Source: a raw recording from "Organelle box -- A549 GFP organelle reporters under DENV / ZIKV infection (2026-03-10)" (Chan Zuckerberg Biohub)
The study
Live human A549 lung adenocarcinoma cells, each well carrying one GFP-tagged organelle marker, were imaged in 3D every 6 h by spinning-disk confocal in two uninfected wells, one Dengue-virus well and one Zika-virus well. The collection allows organelles and cell shape to be compared across these conditions. Nobody chose this field for what it shows.

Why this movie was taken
It is one field of uninfected control well A1. Left, in grey: GFP-tagged NPM1, a marker for the nucleolus, as the archive's maximum projection, which may not span the whole cell depth; shown with gamma 0.7 and fixed contrast, so the brightest parts can saturate. Right: label-free phase of the same field, one plane, reconstructed from brightfield. Four frames, at 0, 6, 12 and 18 h after the first frame; 0.353 µm per pixel. No virus was added to this well; in infected wells filming began a few hours after virus addition, dose not given. Cells can move, divide or detach unseen between frames. No added correction for bleaching, drift or focus. Fields of one well may overlap and are not independent replicates.

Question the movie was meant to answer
Without virus, what do the NPM1-GFP signal, cell number and cell shape look like over 18 h, and does anything change, as a baseline for the infected wells?

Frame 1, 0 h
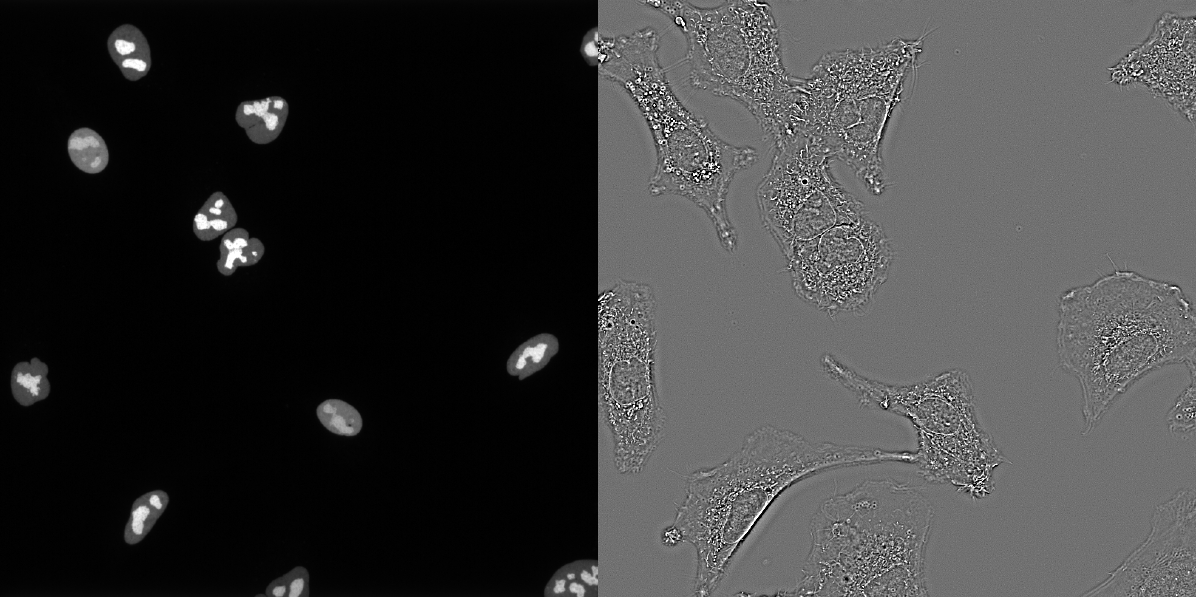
These A549 cells are in interphase and appear to be maintaining active-looking ribosome factories. NPM1 is a pentameric protein that condenses with rRNA and ribosomal proteins into the nucleolus's outer granular component, where ribosomal subunits mature. It exchanges constantly with the nucleoplasm, so its distribution can report nucleolar assembly, stress or the breakdown at mitosis. Dengue and Zika capsid proteins have been reported in nucleoli elsewhere; this uninfected well shows how much NPM1, cell number and shape vary without virus.

About twelve nuclei are present, three cut by the field edge. Most hold NPM1 in a few large, irregular, sometimes joined nucleoli about four to five times brighter than the nucleoplasm, as expected where several rDNA-bearing regions fuse. Two oval nuclei differ: their nucleoplasm is brighter and their nucleoli dimmer, a ratio of only about 1.7. Their total signal lies within the range of the other nuclei, so NPM1 is shared out differently rather than plainly more or less abundant. A cell-cycle transition, partial nucleolar stress or a tagged protein that joins nucleoli poorly could explain this; one frame cannot decide. Several nuclei are lobed, and two lie pressed together, perhaps in recent sisters, neighbours or a binucleate cell.

The cells are sparse, flat and adherent, with broad lamellae and long tails that suggest migration. None is clearly in mitosis, and there is no widespread rounding or detachment.

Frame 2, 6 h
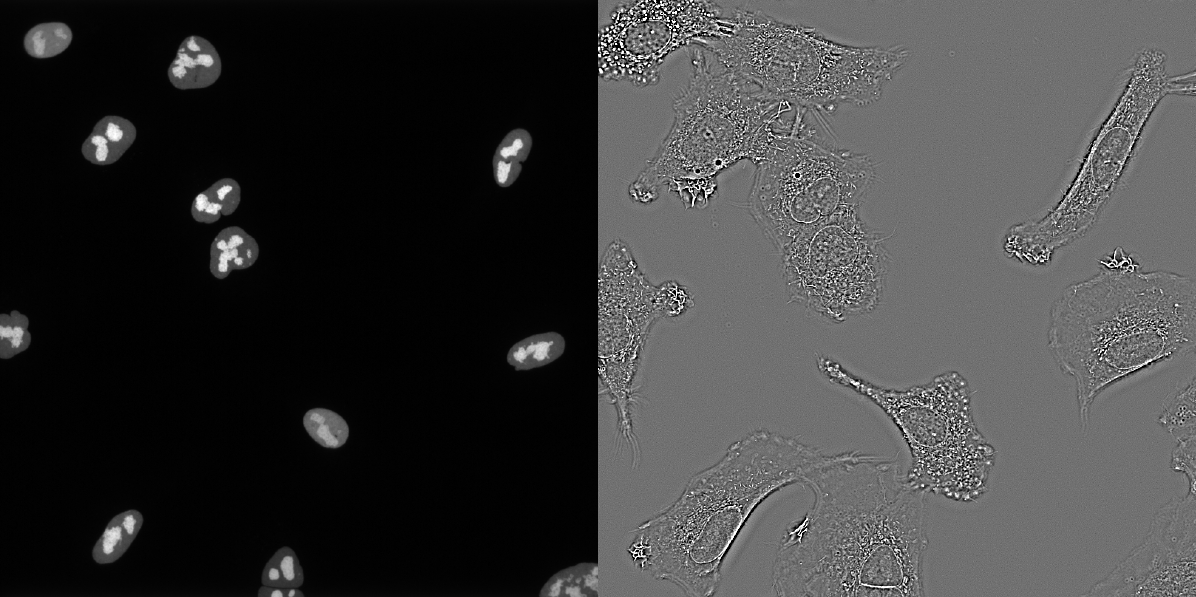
The cells spent this interval migrating and reshaping while keeping their nucleoli assembled. In the upper-left group, the nucleus with dispersed NPM1 most likely travelled past its neighbour, about 42 µm in 6 h. Exchanged positions explain the pattern better than one nucleus reassembling its nucleoli while the other dispersed them, and the dispersed nucleus sits in a cell rich in dense granules at both times. An elongated cell has also moved in from the edge, and several cells now have dense ruffles or blebs at their margins, suggesting active cortical remodelling.

The second dispersed nucleus, in a cell that hardly moved, still has bright nucleoplasm and dim nucleoli, with an unchanged ratio of about 1.7. That weakens a brief mitotic transition as the cause; a stable difference in how well the tagged protein joins nucleoli, or lasting nucleolar stress, remains possible. The two pressed nuclei have separated slightly, and the lower has smoothed its lobes but keeps its branched nucleolus, so nuclear shape can change without nucleolar breakdown.

About twelve nuclei remain, plus a sliver at the lower edge. No division or death is visible, though a division between frames could be missed.

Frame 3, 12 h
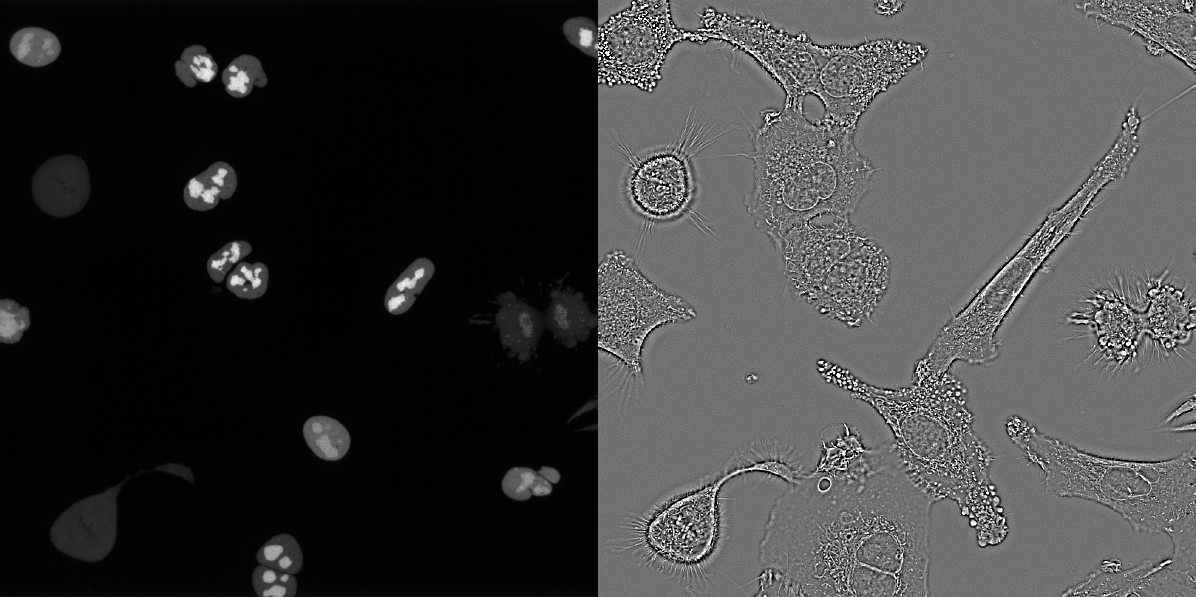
At least three cells have entered mitosis, showing nucleolar breakdown and rebuilding at different stages. Two have rounded up, held by retraction fibres, and NPM1 fills them dimly with no nuclear border, even along one cell's trailing tail; their nuclear envelopes must have opened. A thin dark bar across each is probably the chromosomes lined up at metaphase, excluding NPM1. Two tapering processes at the right edge carry similarly diffuse NPM1, absent from interphase cytoplasm, so a fourth mitotic cell probably lies outside the field. Elsewhere, CDK1 represses rDNA transcription (PMC4449194) and phosphorylates NPM1, lowering its RNA binding (PMC3902904). To the right, a cell is pinching into two blebbing halves, and NPM1 gathers as a grainy patch in each, probably on the chromosomes. Small cytoplasmic specks resemble the nucleolus-derived foci described in other dividing cells.

Other cells may have divided unseen. At the top, two nuclei of about 150 µm² with bright nucleoli replace one of 260 µm². In the lower cell of the central group, two adjacent nuclei with a faint fragment replace one lobed nucleus; division without clear separation or a split lobe could explain this. At the left edge, a nucleus's nucleoli have dimmed and blurred while its nucleoplasm brightened, perhaps early nucleolar disassembly.

The centrally located dispersed nucleus grew from about 170 to 200 µm² with its ratio unchanged, so mitosis is not its cause. A third, lobed one has appeared at the right. The elongated cell's nucleus moved roughly 58 µm with its nucleoli intact.

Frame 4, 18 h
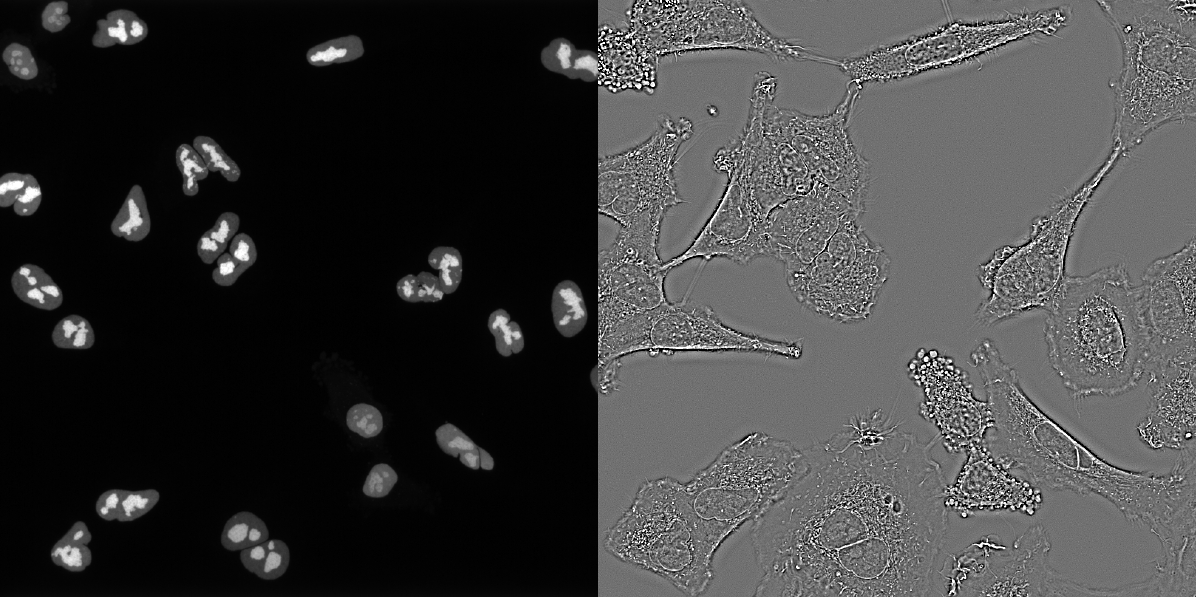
Several cells finished mitosis over this interval and rebuilt their nucleoli. No mitotic cell remains, and about two dozen nuclei stand where about twelve did at the start, though some cells may have migrated in. The tailed cell has probably become a flat, spread pair, and the blebbing cell's likely daughters have respread. Spread cells now fill the left side, where the other rounded cell and the nucleus with blurred nucleoli had been; which pair came from which is uncertain. All these cells carry bright, consolidated nucleoli, consistent with falling CDK1 activity allowing rDNA transcription to resume and NPM1 to condense again.

The two original dispersed nuclei have each been replaced by two smaller, dim-nucleolus nuclei, most likely daughters; the central pair together holds the same NPM1 signal as the nucleus before it. Faint cytoplasmic NPM1 around some suggests recent mitotic exit. The low nucleolus-to-nucleoplasm ratio returns almost unchanged, about 1.5 to 1.7, which favours an inherited difference in how the tagged protein joins nucleoli and argues against arresting nucleolar stress; incomplete reassembly could also contribute. The third dispersed nucleus, on the right, stayed single and kept its pattern, so recent division is not required for it.

The central group's lower nuclear pair persists, and another pair now lies above it; division or binucleation could explain either. A compact cell with two lobed nuclei near the elongated cell's last position raises the same question. The uninfected baseline thus includes proliferation, temporary NPM1 dispersal and strong shape changes.

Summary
NPM1 condenses with ribosomal RNA and proteins into the nucleolar granular component, so its distribution follows nucleolar assembly. At 0 and 6 h, about twelve A549 nuclei were in interphase, most with large, bright, irregular nucleoli. The cells migrated, ruffled and changed shape without losing them, and two nuclei persistently held a larger share of NPM1 in the nucleoplasm.

At 12 h, three cells were in mitosis, with a probable fourth at the field edge. Two had rounded up, probably in metaphase, and NPM1 filled them dimly, because their nuclear envelopes had opened. The third was dividing, with grainy NPM1 gathered in each half. One or two more cells had probably divided since 6 h, leaving paired nuclei. Other work attributes this cycle largely to CDK1, which represses rDNA transcription (PMC4449194) and lowers NPM1's RNA binding (PMC3902904) until mitotic exit.

By 18 h no mitotic cell remained. About two dozen nuclei were present, and the probable daughters of the mitotic cells had respread with consolidated nucleoli. The two original dispersed nuclei had apparently divided as well, giving nuclei with the same dispersed pattern. Six-hour gaps make these lineages inferences, and migration added some cells.

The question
Partly answered. Without virus, NPM1 is mostly nucleolar in interphase (clearest at 0 and 6 h), disperses reversibly in mitosis (12 h) and is nucleolar again in the likely daughters (18 h); a minority of interphase nuclei are dispersed throughout. Nuclei roughly double, through division plus some migration. Cells range from broad and flat to elongated, rounded and blebbing, and no death is evident. Dim or nucleoplasmic NPM1, rounding or blebbing in an infected well is therefore not, by itself, a viral effect. This matters because Zika has been reported to lower the nucleolar share of NPM1 in neural progenitors (PMC5709411).

One field of about twelve starting cells cannot give typical rates or well-to-well variation. Intensity trends are also unsafe, since bleaching and focus are uncorrected and the projection may miss part of the cell depth. Nothing here measures a difference from infection.

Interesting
1. Mitoses may cluster, but probably by chance. No cell was mitotic at 0 or 6 h, but three were at 12 h, where about half a cell is expected if mitosis lasts an hour in a day-long cycle. Three other uninfected fields show no such burst: cells dividing or just out of mitosis are scattered over 6, 12 and 18 h. Low confidence in synchrony; count mitoses across all fields, or image every 10 min with a cell-cycle reporter.

2. Paired nuclei may share cytoplasm. The large flat cell at the lower edge holds two nuclei from 6 to 18 h, the second already just showing at 0 h (moderately confident it is binucleate). The lower central cell's lobed nucleus became a pair with a faint fragment, possibly a micronucleus, suggesting division, failed cytokinesis or a split lobe (low confidence). Test with membrane and DNA dyes, lamin staining and faster imaging.

3. Dispersed NPM1 looks like a separate, heritable class. Across this and three other uninfected fields, about a quarter of 211 whole-nucleus measurements (repeated over time) have nucleoli less than 2.2 times as bright as nucleoplasm, the rest are above 2.6, and none falls between. Total signal overlaps, so expression level alone is a poor explanation. A tagged protein that binds nucleolar RNA weakly is one guess: a natural NPM1 variant lacking the RNA-binding end spreads into nucleoplasm in HeLa cells (PMC3902904). Moderate confidence in the class, low on cause. Sort cells by pattern, sequence the tagged allele, then measure nascent rRNA and FRAP recovery.

